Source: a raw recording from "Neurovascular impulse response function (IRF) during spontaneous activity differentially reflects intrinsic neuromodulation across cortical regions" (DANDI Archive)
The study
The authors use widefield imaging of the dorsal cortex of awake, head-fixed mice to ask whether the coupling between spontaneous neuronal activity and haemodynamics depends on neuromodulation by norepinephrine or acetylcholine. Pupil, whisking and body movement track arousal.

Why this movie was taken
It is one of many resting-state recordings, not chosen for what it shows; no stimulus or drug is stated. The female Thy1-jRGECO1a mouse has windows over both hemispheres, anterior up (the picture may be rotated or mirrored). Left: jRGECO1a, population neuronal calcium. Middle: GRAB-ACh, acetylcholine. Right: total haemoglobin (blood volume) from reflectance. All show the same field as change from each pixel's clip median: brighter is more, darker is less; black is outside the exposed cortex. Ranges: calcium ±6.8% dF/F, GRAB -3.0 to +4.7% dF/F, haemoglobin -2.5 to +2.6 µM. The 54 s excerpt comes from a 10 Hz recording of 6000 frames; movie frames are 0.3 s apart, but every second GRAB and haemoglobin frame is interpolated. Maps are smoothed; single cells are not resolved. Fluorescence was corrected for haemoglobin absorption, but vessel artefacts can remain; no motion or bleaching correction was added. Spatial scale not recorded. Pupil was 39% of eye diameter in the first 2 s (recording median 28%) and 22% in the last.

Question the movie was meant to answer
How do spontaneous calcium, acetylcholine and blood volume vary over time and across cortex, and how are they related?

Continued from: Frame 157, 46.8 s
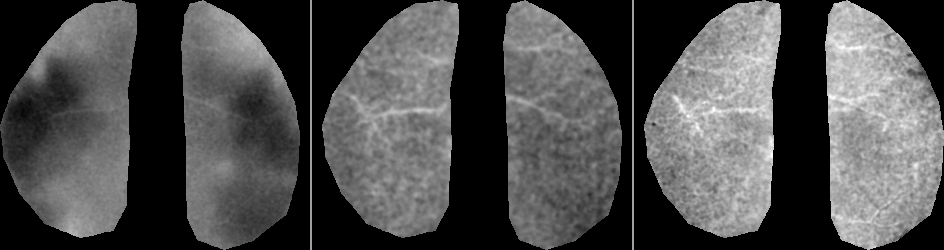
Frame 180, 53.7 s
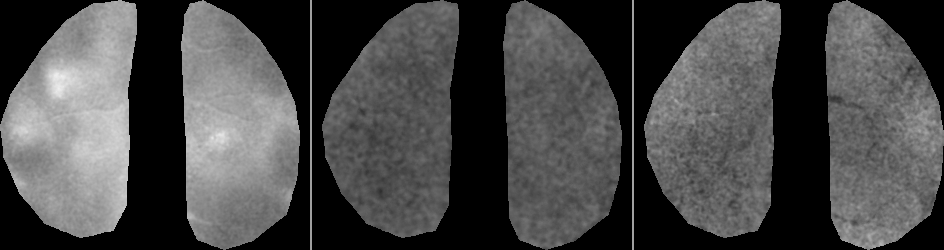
The pyramidal networks swing through further bursts and silences and end in broad activation. Anterior and anterolateral cortex of both hemispheres fires strongly at 47.4 s, then right lateral cortex, probably somatosensory, at 48.0 s beside a left anterolateral silence. At 49.8 s anterior and lateral cortex falls silent on both sides. Left lateral cortex flares alone at 52.5 s and right lateral at 52.8 s; silence then spreads over left central and posterior cortex, and by 53.4 s covers nearly all the left hemisphere and part of the right. Within 0.3 s calcium rises across much of both hemispheres, so shared input probably alternates with local drive.

GRAB-ACh dips at 48.0 s, recovers by 48.6 to 49.2 s, is low at 51.0 s, slightly raised at 51.6 to 52.2 s and low again at 53.4 s during the silence. The 22% pupil at the end would fit waning cholinergic drive with falling arousal, although the mouse still moves.

Blood volume rises anteriorly by 49.2 s, strongly in right anterolateral cortex, one to two seconds after the anterior and right lateral firing. The left rise over recently silent cortex may follow the 47.4 s burst or reflect shared vascular drive. Blood volume falls with GRAB by 50.4 s, through shared arousal or contamination, but recovers by 51.0 s without it. Any dilation after the final activation falls beyond the clip.

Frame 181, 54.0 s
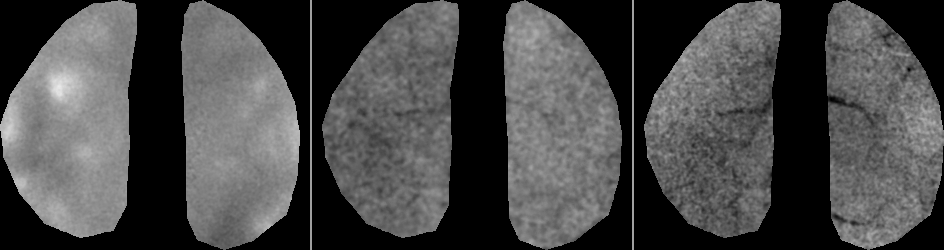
The pyramidal networks lose their broad activation within 0.3 s as acetylcholine rises. Calcium returns near median across medial cortex in both hemispheres and the right central focus fades, while left anterolateral cortex and the left lateral edge, probably somatosensory, keep firing. Shared thalamic or callosal drive probably withdrew, leaving local circuits active.

GRAB-ACh climbs above its median in the right hemisphere but only to about median on the left, the same right bias as earlier surges. Basal forebrain axons may be firing again, so my reading of waning cholinergic drive fits the small pupil average but not this last moment. However, surface vessels darken in both the GRAB and haemoglobin maps, making movement a likely contributor, and the interpolated 53.7 s value cannot time the onset.

Blood volume stays raised in right lateral cortex and falls modestly in left posterior cortex. Neither matches the GRAB rise, so absorption alone explains it poorly.

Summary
Pyramidal networks (jRGECO1a calcium) switch fastest and most locally, within about 0.3 s. Mirror-image anterolateral and lateral areas, probably orofacial and somatosensory, often fire together, probably through shared thalamic or callosal drive. Broad activations (0.0, 3.6–4.8, 14.1, 39.0, 41.7, 43.2, 45.6 s) alternate with deep silences (7.5, 9.6, 15.3–15.9, 26.7, 37.8, 40.2, 49.8, 53.4 s), probably withdrawn firing.

Acetylcholine varies more diffusely, probably reflecting basal forebrain axons. It starts high with a large pupil (39%), peaks at 3.6–4.8, 17.4, 21.6, 39.0 and 45.6 s, and returns to troughs of similar depth near 2.4, 7.2, 20.4, 31 and 36.0 s. Averaged over 2 s it follows body movement (r about 0.5), as cholinergic axons do in other work [PMC10238096], but hardly follows the slow fall in pupil. Several peaks coincide with darkening of vessels and cortex beside the midline, so brain movement or displaced blood may inflate them.

Blood volume swings widely within a second but largely ignores brief silences. It is lowest at 0.6 s, highest at 39.6 and 45.0–46.2 s, and drifts up by about 0.6 µM as the pupil shrinks. That would fit relaxing vessels as arousal falls, but three other recordings checked show no such clear relation.

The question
Partly answered. Averaged over the cortex, calcium barely predicts blood volume. Once the shared fluctuation is removed, blood volume at each place follows local calcium by about 1 s (mean r 0.29, against at most 0.06 when the traces are shifted), weakly but as expected if arterioles dilate after local firing; the same delay appears in three other recordings. The clearest cases are 38.1–38.7 to 39.6 s and 43.2–44.1 to 45.0 s; 31.2 to 32.4 s is weaker. It also rises without a clear local match (11.4 s), and after the medial posterior burst at 20.7 s it rises widely but not most where cortex had fired.

Calcium and acetylcholine are moderately related (r about 0.5, no clear lag). Many acetylcholine peaks come with broad activation (4.8, 17.4, 39.0, 45.6 s), yet strong activation also occurs without one (19.8, 41.7, 43.2 s). Acetylcholine and blood volume share part of their variation, including locally, and sometimes separate (20.4, 39.0 s). Residual haemoglobin absorption could contribute: in other work it explains much of the apparent GRAB response [PMC12119086]. One unperturbed 54 s clip, without norepinephrine, cannot show whether neuromodulation changes coupling.

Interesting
1. Deep regional silences interrupt awake cortex (15.9, 26.7, 37.8, 40.2 s), with neighbouring areas often firing. They are much commoner here than in three other recordings, and occur even while the mouse moves. They could be local down states. The calcium falls are fairly certain, their cause is not. Simultaneous silicon-probe recording, with whisking and pupil traces, would test for real firing pauses.

2. Anterolateral and lateral areas alternate in mirror-image pairs (43.2–44.4 s), yet one side sometimes dominates (left at 8.4 and 54.0 s, right at 38.7 s). Shared thalamic or callosal drive with local competition could explain both. I am fairly confident of the pairing, much less of the mechanism. Silencing callosal axons or thalamus, and tracking whisking and licking, would separate these.

3. Acetylcholine peaks repeatedly favour right frontal-medial cortex (3.6, 4.8, 8.4, 21.0, 39.0, 45.6 s). Two other recordings of this mouse show the same right bias, while another mouse is more symmetric, so uneven sensor expression or a fixed feature of this preparation is likelier than lateralised release. Sensor histology, a ligand-insensitive GRAB mutant, and imaging of cholinergic-axon calcium across mice would test it.

